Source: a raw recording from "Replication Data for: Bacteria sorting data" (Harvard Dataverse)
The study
Group A Streptococcus bacteria are carried by flow through a deterministic lateral displacement (DLD) device, a microfluidic pillar array that sorts particles by effective size (device 1 in the paper). The deposit holds all videos and images taken of bacteria in the device and in batch: short clips along pillar rows, two outlets and an outlet reservoir.

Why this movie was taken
The deposit gives no specific reason; it probably documents what was collected from outlet 1, the 'small' outlet. It shows bacteria suspended in that reservoir. The species is non-motile, so movement is passive; whether the bacteria were alive is not recorded. No stimulus is recorded. Strain, flow rate, scale and real frame interval are unknown; 40X according to the file name. It is a single grey panel, already processed by the authors, probably background-subtracted transmitted light, so brightness is not fluorescence. Objects are bright spots, or rings when out of focus, and cannot be told from debris with certainty. Shown are 233 frames, every third of 697, shrunk to two thirds from a JPEG-compressed source with fixed contrast, so fast motion and fine shape may be lost.
Question the movie was meant to answer (inferred): what objects are present in the small-outlet reservoir, what are their apparent sizes and shapes, and how, if at all, do they move?

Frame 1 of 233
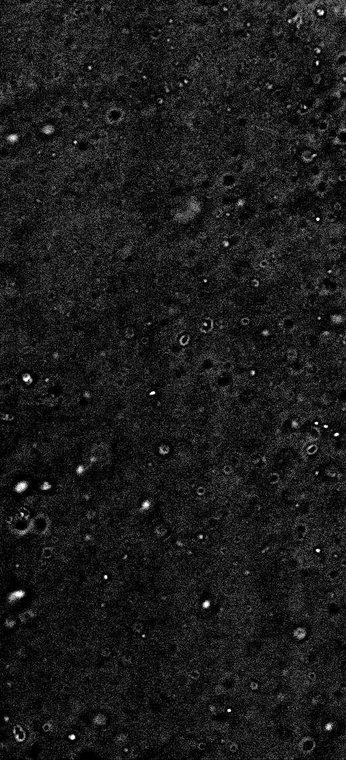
Group A Streptococcus is a spherical, non-motile bacterium. In other work, its cells divide in successive parallel planes and often stay joined by wall material at the septum, so a population ranges from single cocci through pairs to long chains. Division and separation therefore set the size and shape of each particle. A DLD array exploits this: particles with a small effective size follow the streamlines around the pillars, while larger ones are bumped sideways at each row. An elongated chain is ambiguous, because its effective size depends on how it is oriented and rotates. Outlet 1 should thus collect mostly single cocci and pairs, and this movie can test whether longer chains are present too.

The reservoir now holds a dilute, mixed suspension spread through depth: compact bright spots lie near focus, while the rings are probably similar objects above or below it. Many spots are small and round, as expected for single cocci or unresolved pairs. A few are larger and elongated, possibly short chains, clumps or debris, and three spots lie nearly in line near one side, which could be separate cells. No long chain is obvious. One frame cannot show motion; any that follows should reflect flow, Brownian motion or settling, not swimming.

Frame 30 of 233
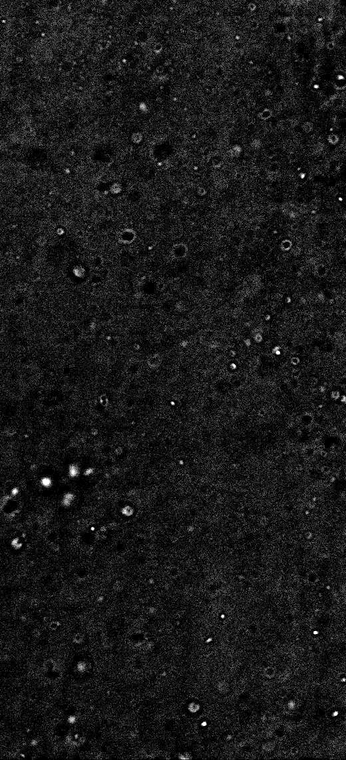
The suspension is being carried passively through the reservoir by a slow residual current, and many particles also cross the focal plane as they go. Across the middle of the field the drift is about three times as fast on the side where particles enter as on the far side, and it slows further toward the top. So a particle loses speed simply by being carried across, and no stage shift could produce this pattern. Two neighbouring rings on the entry side close up by roughly a third by frame 17, the trailing one gaining on the one ahead. Unattached, non-motile bodies in a slowing current would do this.

Several objects pass from ring to compact spot to diffuse blur, supporting the idea that rings are defocused particles. This shared order suggests vertical transport, by settling or flow, though focus drift remains possible.

The note at the start needs tempering: some large, elongated spots swelled and faded as they lost focus, so their size was partly optical. Even so, two objects looked irregular and lobed near focus before rounding into blurs, so small clumps or short chains may be present, though debris is possible. No division or chain separation is visible.

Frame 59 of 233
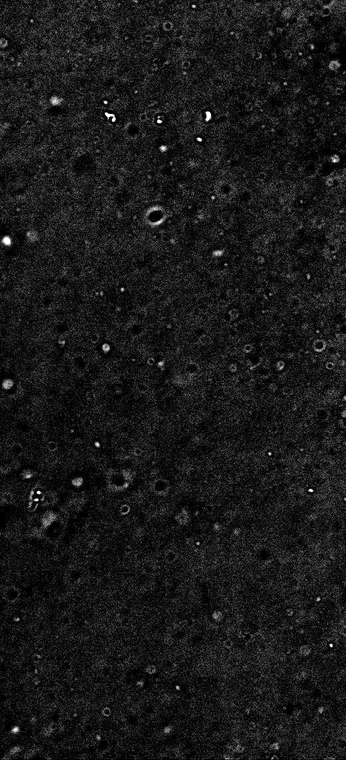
Multi-part particles are now being carried into focus, which strengthens the case that this small-particle outlet holds some clumps or short chains. Three objects in a row near the top approached as dark discs and dark-centred rings, then sharpened into one lobed body, one close pair and one curved body. On the left, another ring resolved into several spots with a curved edge, perhaps a folded chain or clump. Debris remains possible.

The three in the row are separate particles: both gaps between them shrank by about a fifth. This fits the current's slowing along its path, with the leading particle already in slower water. The modest slowing of several tracked objects has the same likely source, at least in part, so it is no sign that the flow is dying.

The lobed object in the left-hand group went from a compact body to a blur. A separate dark disc then came up from behind, moving about one and a half times as fast, and lay over the fading blur by frame 58. Two particles at one place but on opposite sides of focus therefore moved at different speeds, so the current probably also varies with depth. In the cases I could follow, the dark stage came before focus and the diffuse bright stage after it. No chain visibly separated; changes in spot number reflect focusing, not division.

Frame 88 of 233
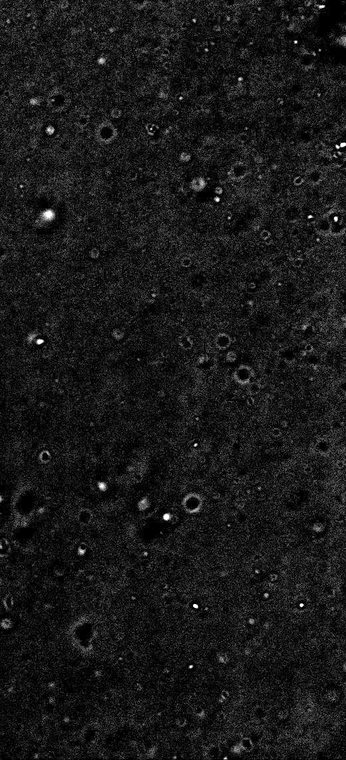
The suspension is still moving as a passive stream whose speed depends mainly on place. Particles newly arriving as dark discs or rings on the left move quickly because the current is fastest there, while the row of three creeps along as it blurs and vanishes farther into the field. At any one place the drift is no slower than it was at the start, so the current is not dying. A slower layer reached through vertical transport could add to the slowing of individual particles.

More compound particles are resolved. The large ring in the upper half shrank to an arc, then a short two-lobed body, perhaps a pair or short chain, before rounding into blur; defocus or tumbling could explain the rounding. Near frame 80 a dark ring on the left sharpened through a cluster of spots into a small forked body. Another dark disc sharpened into a small ring containing several spots, and a looped object entering from the left became compact and then swelled.

At the far side, where drift is almost stalled, a row of rings of increasing size sharpened one after another, ending in an elongated loop that broke up optically into spots. A long chain tilted through focus is possible, but the wide gaps would also suit separate neighbours at graded depths. Clumps or debris remain possible, and no division or swimming is seen.

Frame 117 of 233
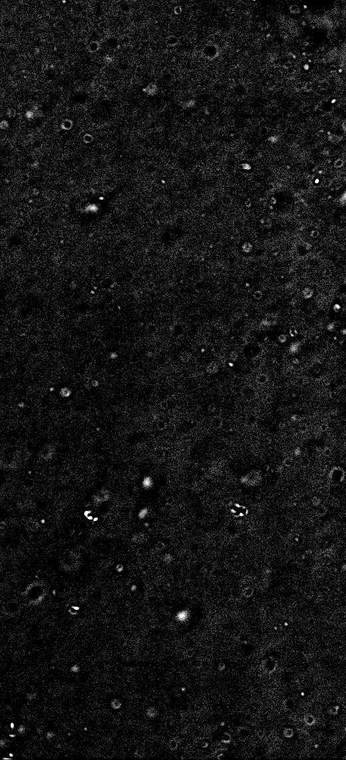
Passive transport keeps bringing compound particles into focus, and most now follow one sequence: dark disc, ring, several spots, compact body, blur. The order is the same each time, which suggests that particles cross the focal plane in one direction. A stacked pair on the left slows by about 30% as it goes through this. Its sideways path into slower water accounts for roughly a third to a half of that; focus drift alone would not slow a particle, so the rest fits vertical transport into a slower layer.

The trailing object sharpens from a dark disc through an oval ring into a curved row of about three or four spots, the best candidate yet for a short, bent streptococcal chain. The dark patch farther along also becomes a ring of spots, and the large lower ring becomes a three-lobed body before blurring; clumps or debris could look similar. Spot counts are not cell counts, because the spots merge optically as focus changes.

If bacterial, these particles either passed as small, perhaps through orientation or flexing, or aggregated after sorting. The stacked pair stays separate, and I see no division.

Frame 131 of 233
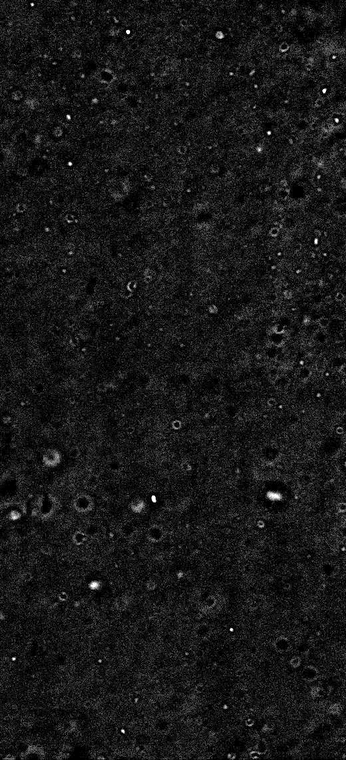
The current is still delivering compound particles, and two stay elongated long enough to strengthen the case for short chains or clumps. The ring of spots right of centre drew into a row of about three or four, then merged into one elongated body without rounding off. Lower left, the oval ring sharpened into two tilted bodies and then fused optically into one; a fainter spot trailing it is probably a separate particle.

The curved, chain-like object became a small looped cluster, then a compact blur, so defocus or tumbling has hidden its form. The oval spot now beside it did not break off: it travelled alongside as a dark disc, then a ring, and its final shape would suit a pair of cocci.

The curved object and the lower-left pair kept nearly steady paces through this stretch, the pair moving faster because it lies nearer the side where the current enters. Over so short a path the current itself should slow by only about 6%, so their steadiness fits passive drift in a lateral gradient. It also shows that marked slowing does not accompany every passage through focus.

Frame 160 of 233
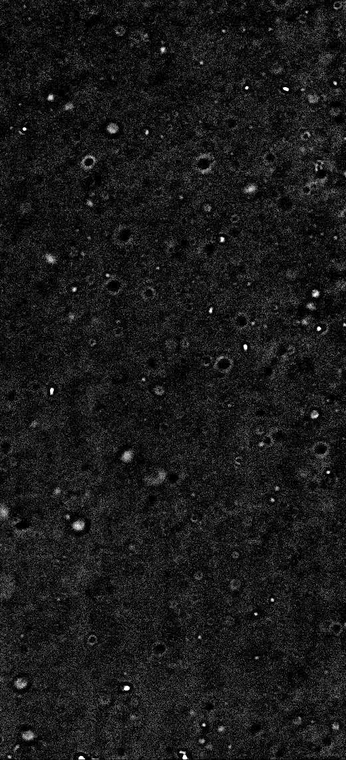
The residual current brings another train of multi-part particles in from the left, and they slow as they pass through focus and farther into the field. The leading two, first seen as dark-centred ovals, lose nearly 40% of their speed as they sharpen and then blur. The current's own decrease along their path would account for about half of that. The remainder suggests that they also pass into a slower layer, although the direction of vertical travel is unknown. A third, arriving later, starts about as fast as the leader did at the same place and the same dark-ring stage, so the flow as a whole has not decayed.

The leader narrows from an oval ring to a slim body with several spots, then two lobes, before rounding into blur. The latecomer also resolves into two lobes, which would suit a pair, short chain or small clump. Its small companion stays separate but keeps pace, so the spots reflect neighbouring particles, with no evidence of division or chain breakage.

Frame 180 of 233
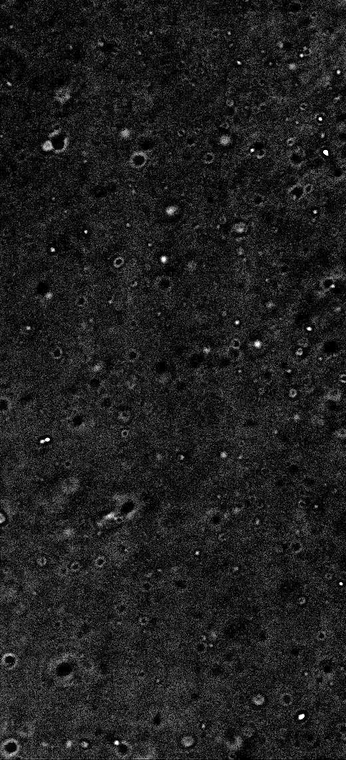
The current now delivers the best chain candidate so far. In the lower left, a particle first seen as a dark oval sharpens into a zigzag row of about three or four bright spots, travels as one body, then blurs and ends as an elongated smear. A bent streptococcal chain would do this, though a clump is possible. Farther up, a dark disc becomes an oval ring and then two sharp touching spots, as expected for a pair of cocci, the form most expected at a small-particle outlet.

The dark disc just ahead of the chain candidate is a separate particle: it pulls away slightly while still before focus. A current that only slowed along its path would close that gap, so the disc probably lies in a faster layer. The chain candidate loses about a fifth of its speed as it blurs, little more than the current's own decrease along its path, and a new dark disc lower down is faster partly because it has just entered where the flow is quickest. Two neighbouring bright bodies on the left drift slightly apart, showing they were unconnected; no division or chain breakage is seen.

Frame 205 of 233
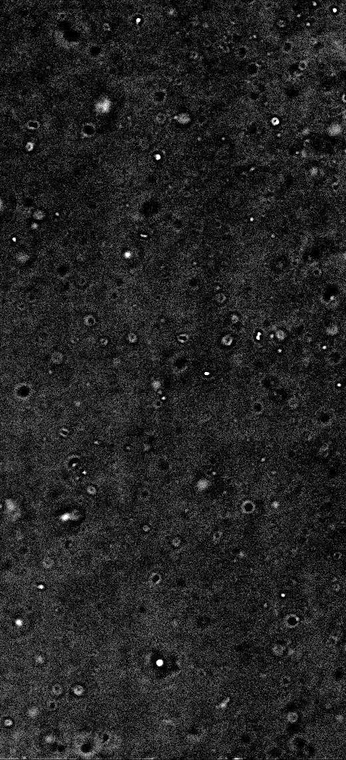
The stream keeps delivering compound particles, and one that has just entered on the left shows its parts at different depths. Its trailing part sharpens to a bright body while the leading part is still a ring, then the leading part sharpens to a short tail as the trailing one blurs. They travel together, as a tilted short chain or clump would, though two close neighbours remain possible. The disc that pulled ahead of the chain candidate also resolves: an oval ring with internal spots becomes a slim, straight body near frame 189, then an irregular one as focus passes. A short chain seen lengthwise would do this, though a clump is possible.

The large dark disc lower down behaves differently. It becomes a smooth ring, then a spot, a ring, a diffuse body and a spot again, without clear lobes. That breaks the single sequence I described earlier and suggests a rounder, more uniform particle, perhaps a compact clump, debris or bubble. It slows by roughly 40%, but much of this is expected as it is carried across into slower water, so it is weak evidence for a slower layer. I see no division.

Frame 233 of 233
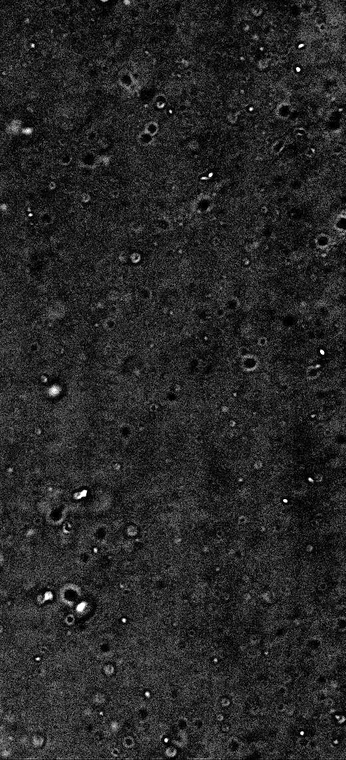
The current now brings in a tight group of large particles at different depths, giving the most direct evidence yet that speed depends on depth. In the lower left, a dark disc still before focus moves about 20–25% faster than its neighbours: it gains steadily on the sharpened body ahead and pulls away from the one behind. They are close neighbours, and a current that only slowed along its path would bring the follower nearer, so lateral differences explain this less well. The disc now appears to touch the leader, but they differ in focus, so this is probably overlap, not aggregation.

The leader sharpened from a dark ring to an oval ring of several spots, then a compact body; its follower also resolves into lobes. Near the top, a large dark body became a double ring and, by frame 223, a looped group of about five or six spots, then a compact body drifting out over the edge. This is among the largest compound particles seen, perhaps a folded chain or a clump. Pairs, short chains or small clumps would fit the others, with debris possible.

Across the movie, small round spots stay common, as expected for cocci or pairs, but larger compound particles recur. Whether they passed the array or aggregated afterwards remains unresolved. Motion stayed consistent with passive transport, without visible division or swimming.

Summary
Group A Streptococcus cells do not swim. In other work, streptococci that divide in parallel planes without separating form chains, and a DLD array has sorted the related S. pneumoniae by chain length [PMC7770818]. Here, a dilute mixed suspension drifted passively through the outlet 1 reservoir. Real times are unknown, so I give frame numbers. At frame 1 most particles were small and round. The drift was steady throughout but uneven: across the middle of the field it was about three times faster where particles entered than on the far side (frame 30 onward). From frame 59, larger particles arriving as dark discs or rings resolved into lobes, pairs or rows of spots, always crossing focus in the same order. The best chain candidate appeared by frame 180, and a tight group of compound bodies was present at frame 233. Many particles slowed as they travelled (117, 160, 205). Their sideways path into slower water explains a large part of this, and a smaller dependence of speed on depth probably explains the rest. I saw no swimming, division or chain breakage.

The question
The movie answers this partly. Small round particles, as expected for single cocci or unresolved pairs, are common throughout. Roughly 50–60 bright objects were visible per frame, and about one in ten was large, although defocus inflates that fraction. A minority are compound: lobed or paired bodies (59, 233), a two-spot body (180), bent rows of about three or four spots (117, 180), a slim straight body (189) and a looped group of about five or six spots (223). These are probably short chains or clumps. No clear long chain was seen; a row at the far side (67–90) could be one, or separate neighbours. Motion is passive drift, fastest on the entry side. The one-way order through focus suggests vertical transport. Continuous focus drift could give that order too, but is unlikely, because speed at each place stayed constant. Settling and Brownian motion were not separated. Absolute sizes are unavailable without scale, spot counts are not cell counts, and debris cannot be excluded.

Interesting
First, compound particles recur in the small outlet (59, 117, 180, 233). They may have passed the array through orientation or flexing, or aggregated afterwards. I am fairly sure they are compound, but not of their identity or origin. Imaging stained bacteria at the last pillars and in the reservoir over time would separate these possibilities.

Second, the current slows along its path with little sideways spreading to make up for it. If the liquid is incompressible and these speeds are typical of it, it should also be moving vertically, which could carry particles through focus without settling. Particles before focus moved about 10–15% faster, on average, than sharp ones at the same place, and one such disc overtook its neighbours (233). I am sure of the lateral gradient, moderately sure of the depth effect, and cannot give the direction of travel. Calibrated z-stacks with tracer beads, with and without flow, would test it.

Third, large particles often arrive as close neighbours (59, 160, 233). They could be fragments of one clump, or simply share a streamline in a current that draws particles closer together; my confidence is low, as no breakage was seen. Comparing their spacing with random arrivals, and filming upstream for breakage, would test this.

